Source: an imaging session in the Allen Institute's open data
# In one mouse, a task quiets motor cortex cells that were busy at rest, and the rewarded neuron has to climb back

A mouse in this experiment earned water by activating one neuron in its motor cortex. Over sixteen minutes that neuron grew more active and the water came sooner, which looks like ordinary learning. The minutes before the task change the picture. The neuron had been busier while the mouse sat unrewarded than it was in the first trials, and its resting activity would have won most trials without any learning.

When the task began, the local circuit exchanged one set of active cells for another, and the rewarded neuron at first lost activity. Part of its later gain was recovery. The gain came first within trials and then between them, so that by the end the neuron was delaying the very trials it was meant to win.

## The circuit and the experiment

The cells lay 125 µm deep in primary motor cortex, in upper layer 2/3, of a seven-month-old female mouse. Excitatory neurons in this layer combine sensory, thalamic and local input, and feed the deeper neurons that carry the cortex's output. Here they made the calcium indicator GCaMP6s, whose brightness follows firing with a blur of about a second. Twenty-one hand-picked cells were followed at 19 frames per second: the "conditioned neuron" that controlled reward, and 20 neighbours in the same field of view.

Each trial began with a water spout withdrawing and a tone. Whenever the conditioned neuron's brightness exceeded a fixed threshold, the spout stepped closer. Nine steps, about 6 mm, within ten seconds let the mouse lick for water. The next trial could not begin until the neuron had stayed below threshold for half a second. The mouse succeeded on 51 of 69 trials and collected the water a median of 0.12 s after the spout arrived, often licking before it got there. It evidently knew the apparatus, although its training history is not recorded.

The cells were followed through two rest periods, of about three and two minutes, before the task. Unusually, a pulse of blue light, typically lasting two seconds, followed every trial. The second rest period contains regular interruptions with the same optical signature, so it almost certainly had the light too. The cells could not be seen during the pulses. The records call the light photostimulation, and the mouse had received an unnamed virus, so the pulses may have been meant to excite or inhibit some cells.

Below, a cell counts as "active" when its brightness is clearly above its own noise. Response sizes are percentages above baseline brightness, and changes in them are given in percentage points.

## 1. The task changes which cells are active, with little change in the total

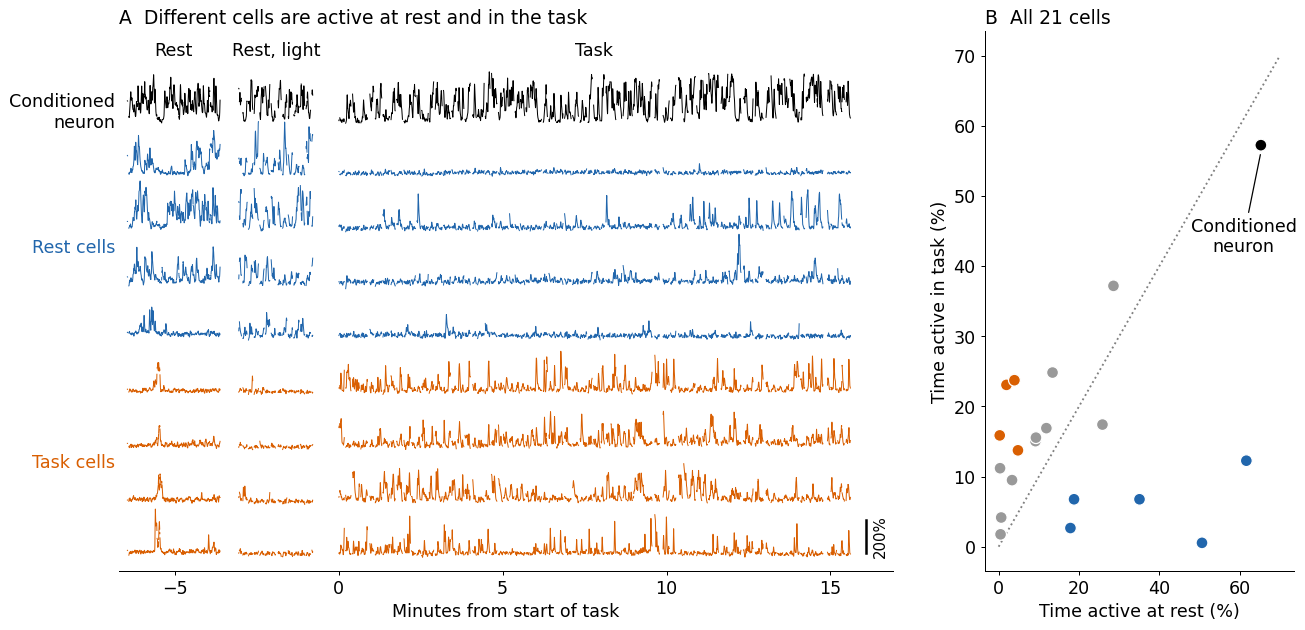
The average cell was active for 19% and 15% of the two rest periods and for 16% of the task. That steady average hides a near-complete exchange among half of the neighbours. Five "rest cells" fell from being active 37% of the time to 6%. Five "task cells" rose from 3% to 20%. Each of these ten changes exceeded what shuffled stretches of the recording produced (p < 0.01). The figure shows four cells of each kind, in blue and orange.

The most extreme rest cell was active for 51% of the rest periods and 0.5% of the task. Across all 20 neighbours, a cell's activity in one rest period predicted its activity in the other (correlation 0.79), but gave no positive prediction of its activity in the task (0.00 and −0.31). The exchange was already complete in the task's first minute, when the rest cells were active under 1% of the time.

Loss of focus is an unlikely cause. The imaging plane drifted by only about 3 µm, the silenced cell kept its baseline brightness to within 5%, and some other rest cells later resumed firing. Light alone did not cause the exchange either, since the resting pattern persisted through the rest period with pulses. The pulses may not have been inert, however: just after them the average cell was 12 points dimmer than just before (12 pulses, p = 0.02). The rest cells and the conditioned neuron dimmed most, by about 30 points, so the light may briefly have inhibited whichever cells were firing.

The likely cause is a change of behavioural state. In whisker motor cortex, more than half of layer 2/3 neurons are inhibited during whisking, and movement reorganises which cells fire without a sustained rise in overall rate (Sreenivasan et al., 2016, PMC5196025). In layer 5 of forelimb motor cortex, movement suppresses some neurons by damping their voltage fluctuations and excites others through noradrenaline-dependent drive (Schiemann et al., 2015, PMC4451462). Either kind of mechanism could be at work here, but neither was measured.

## 2. One spontaneous movement recruits the task cells

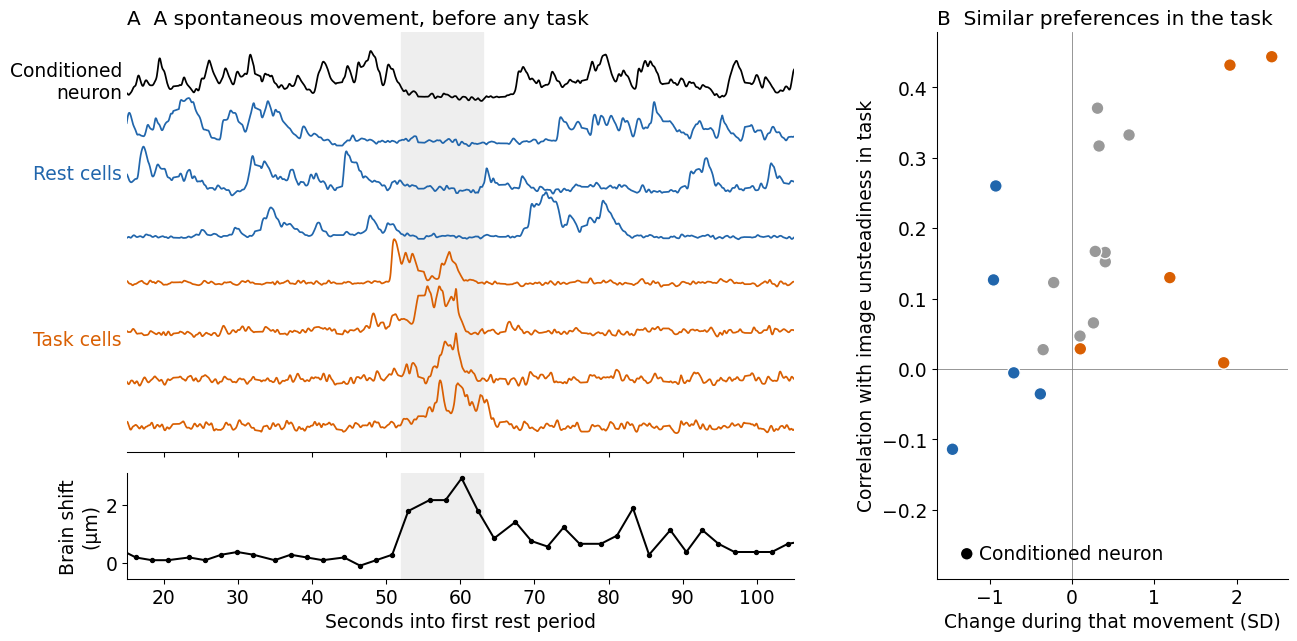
About a minute into the first rest period, the brain shifted by 2 to 3 µm for roughly eleven seconds, presumably because the mouse moved. Four of the five task cells came on, one after another. As a group the task cells were active for 49% of this episode, against under 2% of the remainder of that period. The rest cells fell from about 40% to a few percent, although some had gone quiet beforehand.

The conditioned neuron sided with the rest cells. It stayed below threshold for 15 s, whereas its next longest pause in that period was 6 s.

One episode is an anecdote, but similar preferences appeared during the task. Outside licking, the cells that the episode had excited tended to be most active when the image was unsteady, a rough sign of body movement (rank correlation across 21 cells 0.5 to 0.65, depending on the measure), though only two of the five task cells did so strongly. The conditioned neuron had the most negative relation to unsteadiness of any cell (−0.26), but this came from the still intervals between trials and was absent within trials.

Tissue movement can itself change a cell's apparent brightness, and some of this agreement could be optical, since even the silenced cell brightened slightly with unsteadiness. The large, staggered transients in the task cells look like firing, however, and not like one shared displacement. The simplest reading is that the task recruits cells already driven by movement or arousal, and that the conditioned neuron may prefer quieter moments.

## 3. Part of the conditioned neuron's gain is recovery

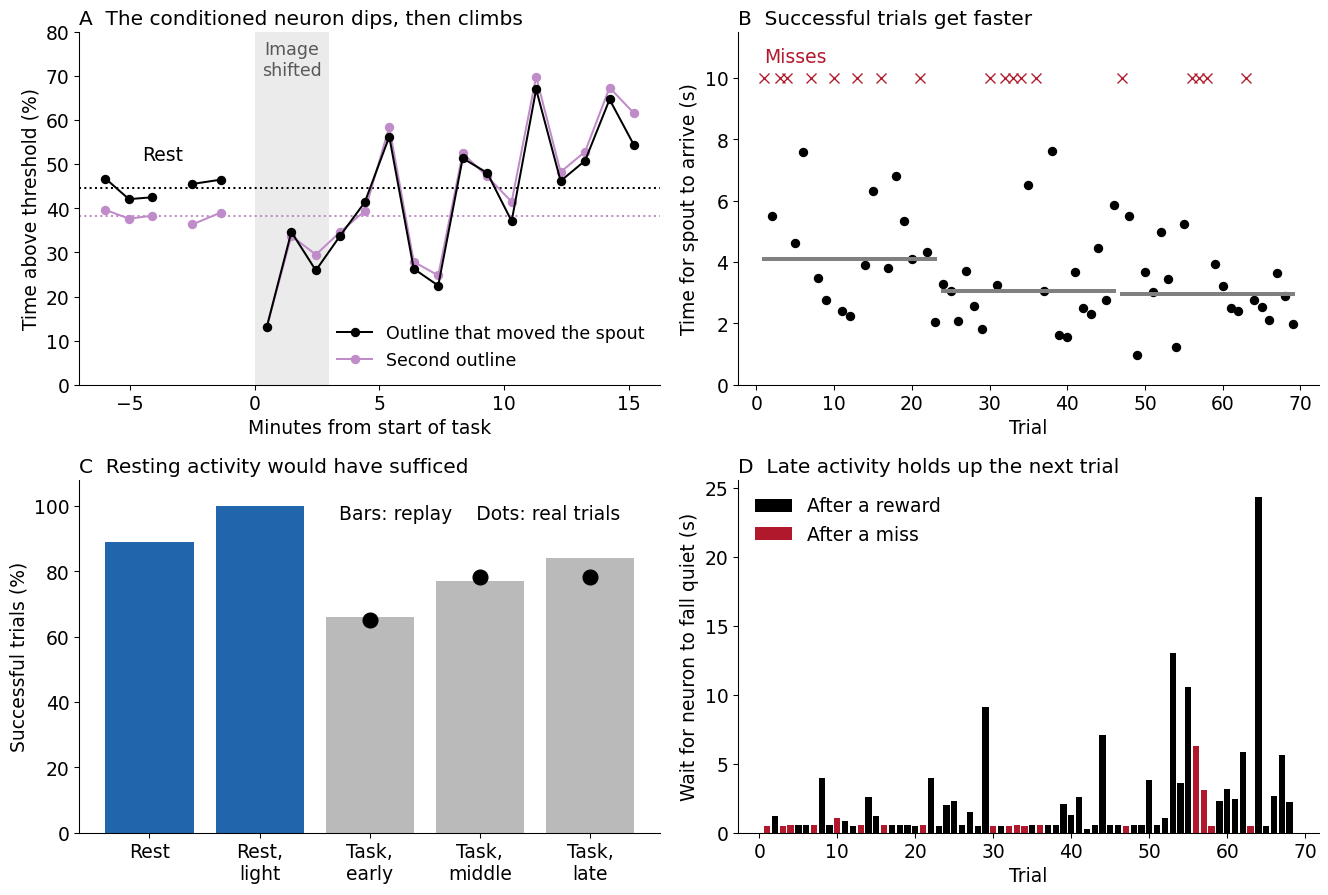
At rest the conditioned neuron spent 45% of its time above the threshold. In the first minute of the task it spent 13% there. Over the early, middle and late thirds of the trials the figure climbed from 30% to 41% to 54%. The climb was reliable (p = 0.009), and so was the early deficit relative to rest (p = 0.009). The late excess over rest was less certain (p = 0.07). The neuron's highest peaks brightened by only about 9%, so it mainly changed how long it stayed on.

The size of the dip is less secure than the climb. It was deepest in the first three minutes, when the image sat about 4 µm to one side and the neuron looked 10 to 15% dimmer even when quiet. Allowing for that raises those minutes from 26% to between 31% and 34%, still short of rest. The neuron also happened to be measured through a second, overlapping outline, which gives 38% at rest, 30% early and 57% late. Recovery therefore accounts for roughly 30 to 60% of the climb, depending on the outline.

Performance followed the climb. The median successful trial shortened from 4.1 s in the first third to 3.0 s in the last (trend p = 0.03). Successes rose from 15 of 23 trials to 18 of 23, too small a change to distinguish from chance.

The neuron's brightness predicts the spout's movement well enough to give the right outcome on 31 of 34 held-out trials, so its resting activity can be replayed as though it had been driving the spout. The two rest periods would have won 89% and 100% of trials. The mouse actually won 74%. With a less generous conversion from brightness to steps, rest wins just under 80%, still well above the early task.

Good performance at rest is largely built in, because the threshold was set near the neuron's median resting brightness. The surprise is that the neuron at first did worse in the task. Late successes, at 3.0 s, were faster than the 3.8 to 3.9 s of replayed rest, so a real learned gain may sit on top of the recovery.

## 4. The neuron gains first within trials, then between them at a cost

A neuron ideally suited to this task would fire after the tone and fall silent after the reward. At first this one moved in that direction. From the early to the middle third, its brightness during the average trial rose from 58% to 88% above baseline (p = 0.04), while between trials it barely changed (66% to 69%). Nearly all of the speeding of successful trials happened then.

In the last third the pattern reversed. Brightness within trials levelled off at 94%, while between trials it rose to 103% (p = 0.04). This extra activity did not come in the first seconds of drinking. It was present four to five seconds after the reward, as the light ended. The neuron's rise at trial start showed no lasting growth: 47, 56 and 41 points across the thirds.

Because each trial had to wait for the neuron to go quiet, this persistence had a price. Waits longer than two seconds followed 3 trials in the first third and 14 in the last, and the longest lasted 24 s. Of the session's 23 long waits, 21 followed a reward. Total waiting grew from 23 s to 93 s, more than cancelling the 39 s saved within trials. The mouse earned 3.1 rewards per minute at the start, 3.6 in the middle and 3.1 at the end.

The neuron's timing relative to the tone bought few extra successes. Replaying its task activity from arbitrary quiet moments gives success rates of 66%, 77% and 84% across the thirds, close to the real 65%, 78% and 78%.

The first phase resembles the average result in this task, where reward rate rises by about 0.6 per minute over 40 trials. Lingering activity after reward is also typical, and lengthens the interval between trials by about a second (Daie et al., 2026, preprint, PMC12991118). Here the waits grew by about three seconds, enough to erase the benefit. The late activity could reflect a mouse settling after its drink, or a growing after-effect of the light, which preceded every wait.

## 5. Other cells climb with it

The conditioned neuron had the largest increase in raw brightness over the task. Relative to each cell's own variability, however, it ranked only fourth of 21. Two of the three cells ahead of it were rest cells. One went from being active 6% of the time in the first third to 25% in the last, and the other from 1% to 12%. Neither had any control over the spout.

A plausible guess is that the mouse settled as it drank and grew used to the trials, letting part of the resting pattern return. The mouse might also have learned that settling brought water. These two accounts predict much the same activity.

The circuit did not simply go back to rest, though. The most strongly silenced cell never returned, another rest cell declined further, and the task cells stayed nearly as active as before (20% of the time early, 19% late). Across all neighbours, a preference for rest did not reliably predict later growth (rank correlation 0.34, p = 0.15). If one process lifted all the climbing cells, it reached only a subset of the circuit.

## 6. Within a trial, the neighbours follow the task more than the conditioned neuron

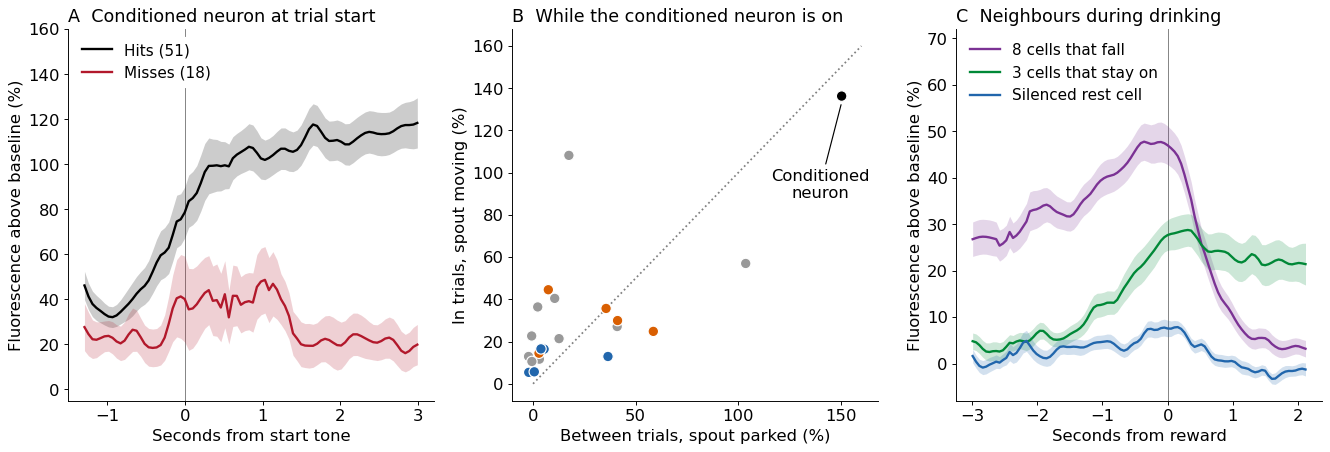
Hits and misses separated early. In the first two seconds after the tone, the conditioned neuron averaged 104% above baseline on hits and 34% on misses, partly by definition, since this activity moves the spout. The neighbours' activity just before the trial did not predict the outcome (0.53 on a scale where 0.5 is chance). Nor was the image any less steady on misses, so "the mouse fails when it fidgets" is too simple an account.

Part of the neuron's apparent response to the tone is a product of the rules. A trial starts only after the neuron dips, and a busy neuron rebounds from any dip. Its rise begins before the tone. The rise of 50 points was larger than the roughly 25 points that followed matched dips elsewhere in the task (p = 0.004), but not clearly larger than the roughly 35 points that followed matched dips at rest.

Six of the 20 neighbours rose reliably at trial start, and six, partly the same cells, rose as the spout completed its approach. They could be partners that fire whenever the conditioned neuron does, but the waits argue against this. During the waits the conditioned neuron was as bright as when it was driving the spout (150% against 136%), yet the spout stood still. Five neighbours were 24 to 91 points dimmer in that situation, while a few others tended to be brighter. The most striking averaged 108% above baseline when the spout was moving and 17% when it was parked. The gaps narrowed but persisted, at about 20 to 60 points, more than three seconds after the light. Over the whole task, no neighbour correlated with the conditioned neuron by more than 0.22.

The same output from the conditioned neuron can thus occur within quite different patterns of surrounding activity. These five neighbours were also moderately active during trials when the conditioned neuron was below threshold. They may reflect body movement, attention to the spout, sensation of it or preparation to lick, arriving through inputs that the conditioned neuron largely does not share.

## 7. Eight neighbours fall quiet as the mouse drinks

On reward the mouse licked about seven times a second, typically for three seconds. Despite this vigorous movement, no neighbour became reliably brighter than it had been as the spout arrived. Eight of the 20 fell, on average from 46% above baseline to 4% within two seconds. Five of these simply returned to about their level before the trial, as if an approach response had ended. The other three dropped 20 to 50 points below that level. The fall is about as quick as this slow indicator can report, suggesting that firing stopped close to the first licks. A few other cells that had risen during the approach stayed on.

Licking shifted the brain by about 1 µm, but this is unlikely to explain the fall. The silenced rest cell changed by only 8 points over the same interval, and the eight cells dimmed by only 5 points on trials when they were already quiet. The conditioned neuron's own behaviour during drinking is uncertain, because its two outlines fell by 19 and 94 points.

The cells that fell seem concerned with obtaining the water more than with consuming it. Most may just lose their input when the spout arrives, while circuits engaged by licking may inhibit the three that dropped further.

## What this session adds

In this one mouse, the active population of upper motor cortex depended strongly on context, and a neuron that was busy at rest was not thereby busy in the task. Measured from the first trials, the conditioned neuron nearly doubled its time above threshold. Measured from rest, it lost activity, regained it and ended 9 to 19 points ahead, depending on the outline.

Other work shows that learning this task can change local connections in motor cortex (Daie et al., 2026). Nothing here excludes that, but a shift in state could explain much of this session without it. No pupil or body-movement record was available to test that idea directly. There was also no rest period after the task, and no task without the light, whose slower effects therefore remain unknown. The cells were few and hand-picked, so their proportions describe this sample and not the whole layer.

